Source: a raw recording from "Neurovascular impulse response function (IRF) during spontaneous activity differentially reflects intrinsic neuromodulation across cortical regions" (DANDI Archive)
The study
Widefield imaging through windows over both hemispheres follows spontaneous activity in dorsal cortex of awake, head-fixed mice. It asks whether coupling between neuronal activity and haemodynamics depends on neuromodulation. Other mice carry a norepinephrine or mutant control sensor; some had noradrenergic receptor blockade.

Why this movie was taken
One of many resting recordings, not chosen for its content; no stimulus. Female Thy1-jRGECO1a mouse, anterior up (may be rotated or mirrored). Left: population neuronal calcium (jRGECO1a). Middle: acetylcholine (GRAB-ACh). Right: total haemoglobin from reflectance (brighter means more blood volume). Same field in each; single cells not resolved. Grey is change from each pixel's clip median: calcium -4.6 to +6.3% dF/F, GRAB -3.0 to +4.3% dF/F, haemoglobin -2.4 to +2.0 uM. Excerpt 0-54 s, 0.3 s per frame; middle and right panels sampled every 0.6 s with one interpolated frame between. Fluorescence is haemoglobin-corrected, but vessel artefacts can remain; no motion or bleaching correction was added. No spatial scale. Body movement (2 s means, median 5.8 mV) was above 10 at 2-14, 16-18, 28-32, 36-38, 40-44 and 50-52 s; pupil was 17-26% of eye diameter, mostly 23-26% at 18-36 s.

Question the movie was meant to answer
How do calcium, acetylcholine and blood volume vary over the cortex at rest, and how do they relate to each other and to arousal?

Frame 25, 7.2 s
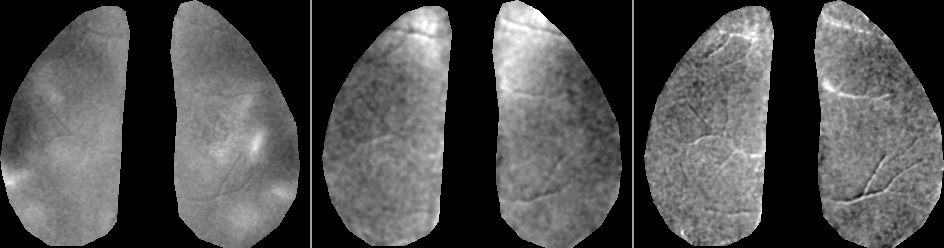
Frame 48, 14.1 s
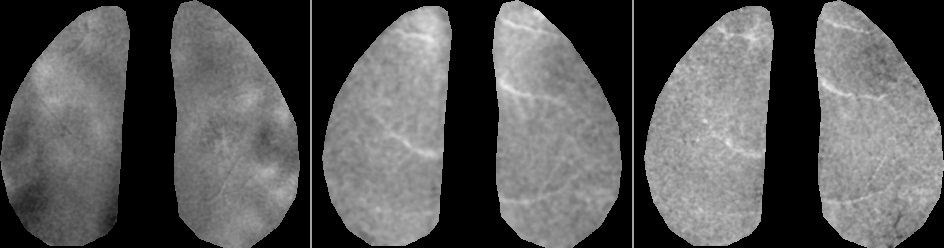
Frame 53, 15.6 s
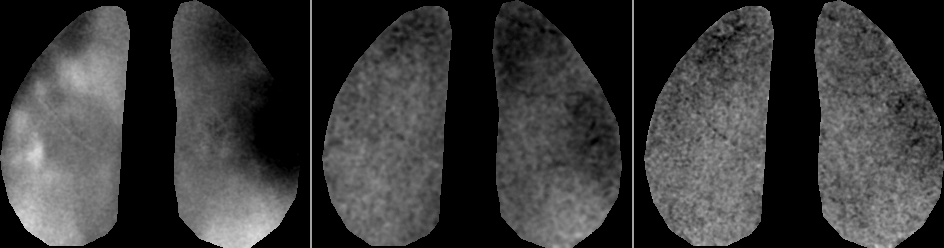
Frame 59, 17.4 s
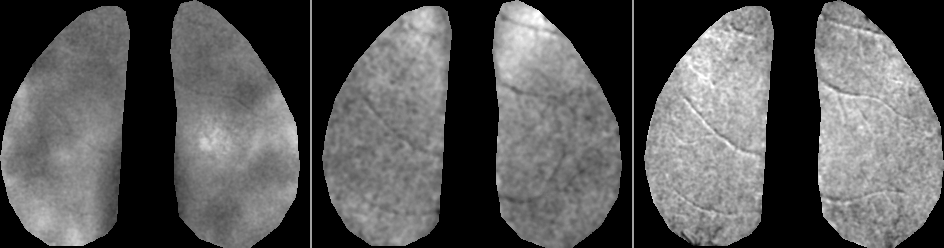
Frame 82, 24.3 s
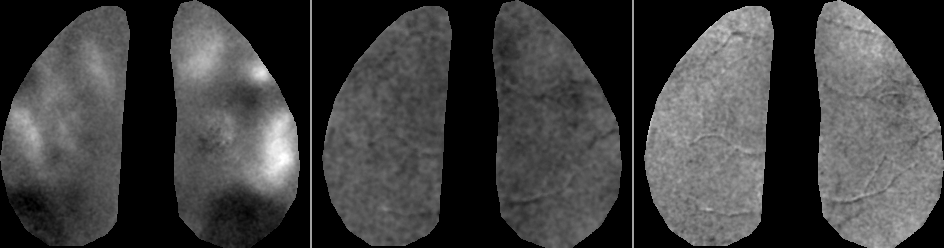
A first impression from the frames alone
A fixed satellite population beside the central patch fires with it, and sometimes alone. A small elongated calcium focus appears at nearly the same place lateral to the patch at 7.2, 12.3 (weakly), 30.6, 43.2 and 50.1 s. At 7.2 s it is strong while the patch core is near its median; at 43.2 and 50.1 s it fires with the patch but is separated from it by a dimmer gap. At 30.6 and 50.1 s a narrow streak also runs toward the posterolateral edge, mirrored in the other hemisphere at 50.1 s. This repeated geometry suggests a small network (patch, satellite, posterolateral streak) rather than spread from one burst. Inference: separate somatosensory representations, such as two limbs or limb and trunk, recruited together in larger movements. The notes call these scattered lateral foci and do not identify a recurring node.

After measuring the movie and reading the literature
A fixed small hotspot beside the central patch
In one mouse, a small spot of cortex beside a large active patch lit up 14 times at nearly the same place across two recordings, usually with the patch but absent from most of its strong moments, as a separate piece of the body map might; what it represents was not tested.

Body-part identity and cause are untested: there was no touch mapping, atlas, raw fluorescence or limb video. What follows is one mouse.

The focus is real and fixed. It exceeds 1.3% local contrast in five events here, including four of the reader's five times; 12.3 s is weak. Freely fitted centres vary by SD 0.4 x 2.0 px. In the same mouse's other recording nine more events vary by 1.1 x 1.8 px. The key test was replication: vessels alone predicted where the site should fall in that recording, and of 35 local maxima outside the patch it is the strongest in both. Those nine events were chosen by contrast at the predicted site, but their fitted centres were free and the 35-site ranking does not depend on them. Other lateral foci recur too, so it is the strongest of several fixed sites rather than unique, and by simple peak counts it is not extreme.

It usually fires with the patch: the core is above its 80th percentile in 11 of 14 events, and a dimmer gap separates them in 13. The reverse does not hold. Only 17 of 54 patch-high frames carry a clear satellite, and equal core bursts give contrast +2.28 (50.1 s) or -0.68 (9.0 s). That argues against overflow. 'Sometimes alone' is overstated: no strong event here has a below-median core, and 7.2 s sits at the 73rd percentile.

The proposed network is only weakly supported. The posterolateral streak is high in 10 of 14 events, but its partial correlation with the satellite is 0.51 here and 0.27 in the other run, where the left streak is -0.19. No order in time is resolvable at 0.3 s.

Could the processing make it? Smoothing of 0.8-1.5 px is much narrower than the blob; per-pixel median subtraction only shifts a baseline; keeping every third frame may alias fast events but cannot fix their position. Haemoglobin correction is an unlikely source, as local blood-volume contrast is flat; vessel-edge strength is ordinary. A labelling hotspot with its own activity remains possible. The two 54 s excerpts cannot give a rate for the animal.

I infer separate somatosensory cortex at the medial edge of a putative whisker field, from a bright ring round a dark oval at 39.9 s. One other mouse gave a weak candidate, three movies none, and no mirror partner was found.

The nearest opened paper, PMC7179949, already separates correlated local nodes in somatosensory cortex; PMC5328594 describes recurring spontaneous sub-networks. What is left is this site in this mouse. The source paper was not available to read.

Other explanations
1. Locally enhanced labelling or optical clarity (about 15%). For: a spot in the high-pass SD map; the patch itself is finely textured; position recurs in the same mouse, as a labelling spot would. Against: contrast correlates only 0.31 with global signal here, 0.52 in the other run, and is negative in a patch burst of the same size at 9.0 s (-0.68). Test needed, not possible: raw baseline fluorescence. A hotspot with its own activity is not excluded.
2. Vessel-edge or motion artefact (about 4%). For: a vessel tip lies about 10 px away and edges show at 7.2 s. Against: blob much wider than edges, ordinary edge index, flat HbT contrast. Test needed, not possible: motion correction of raw frames.
3. Spread from the patch (about 4%). For: patch active in 11 of 14 events; no gap in 1 of 14; strongest neighbour in half of each clip is the patch rim. Against: gap in 13 of 14; 12 of 54 patch-high frames have contrast below 0. Spread faster than 0.3 s cannot be timed.
4. Chance among shifting foci (about 2%). Against: replication at a predicted site.
5. Limb or trunk representations recruited in larger movements (reader's wording): a specific form of the favoured account, untested.

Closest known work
NEAREST: PMC7179949, LocaNMF (opened, passages): wide-field data split into localized components, often several per atlas region, with separate lower- and upper-limb S1 regions correlated in time. Same: fixed neighbouring S1 nodes that co-activate. Differs: task data, not this site. Left as new: only this particular site and its recurrence across two resting recordings of one mouse.
PMC5328594 (opened, passages): mouse spontaneous motifs group into recurring sub-networks; map labels include limb, barrel, trunk and unassigned S1. Differs: grouped by single-neuron spikes.
PMC9243138 (opened, passages): barrel field and surrounding dysgranular zone differ functionally; a possible identity, no spontaneous wide-field foci.
PMC10097678 (opened, passages): evoked forelimb maps and separate limb/whisker silencing targets.
PMC11177117 (opened, passages): same line and sensors, evoked barrel responses.
PMC6814845, PMC3290658 (not opened, search abstracts): hindlimb-related mouse mesoscale activity; rat whole-body S1 maps.

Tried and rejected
Mirror satellite on the left: correlation peaks not above the random-seed null; left foci are visible (frame 116 of the other run) but homology not established. Lead or lag: none at 0.3 s. Local HbT response: lagged contrast correlation at most 0.16. GRAB contrast correlates 0.42 with calcium but 0.76 with HbT, so not read as acetylcholine. Thy1_211 candidate (263,143): searched after the fact, contrast 1.42, 2.8% of comparison pixels as strong, 6.6 px from the landmark prediction (0.96 there), second-half maximum elsewhere: suggestive only. Corrections: a check used wrong GRAB/HbT panel offsets, redone with verified offsets; the registration prediction with the offset corrected is unchanged, (256.2,148.8). The 38 px patch exclusion in checks contained the satellite pixel itself; a check repeats the ranking for exclusions of 28-42 px: main 0.05-0.11% of pixels as strong, other run 0-0.04%.

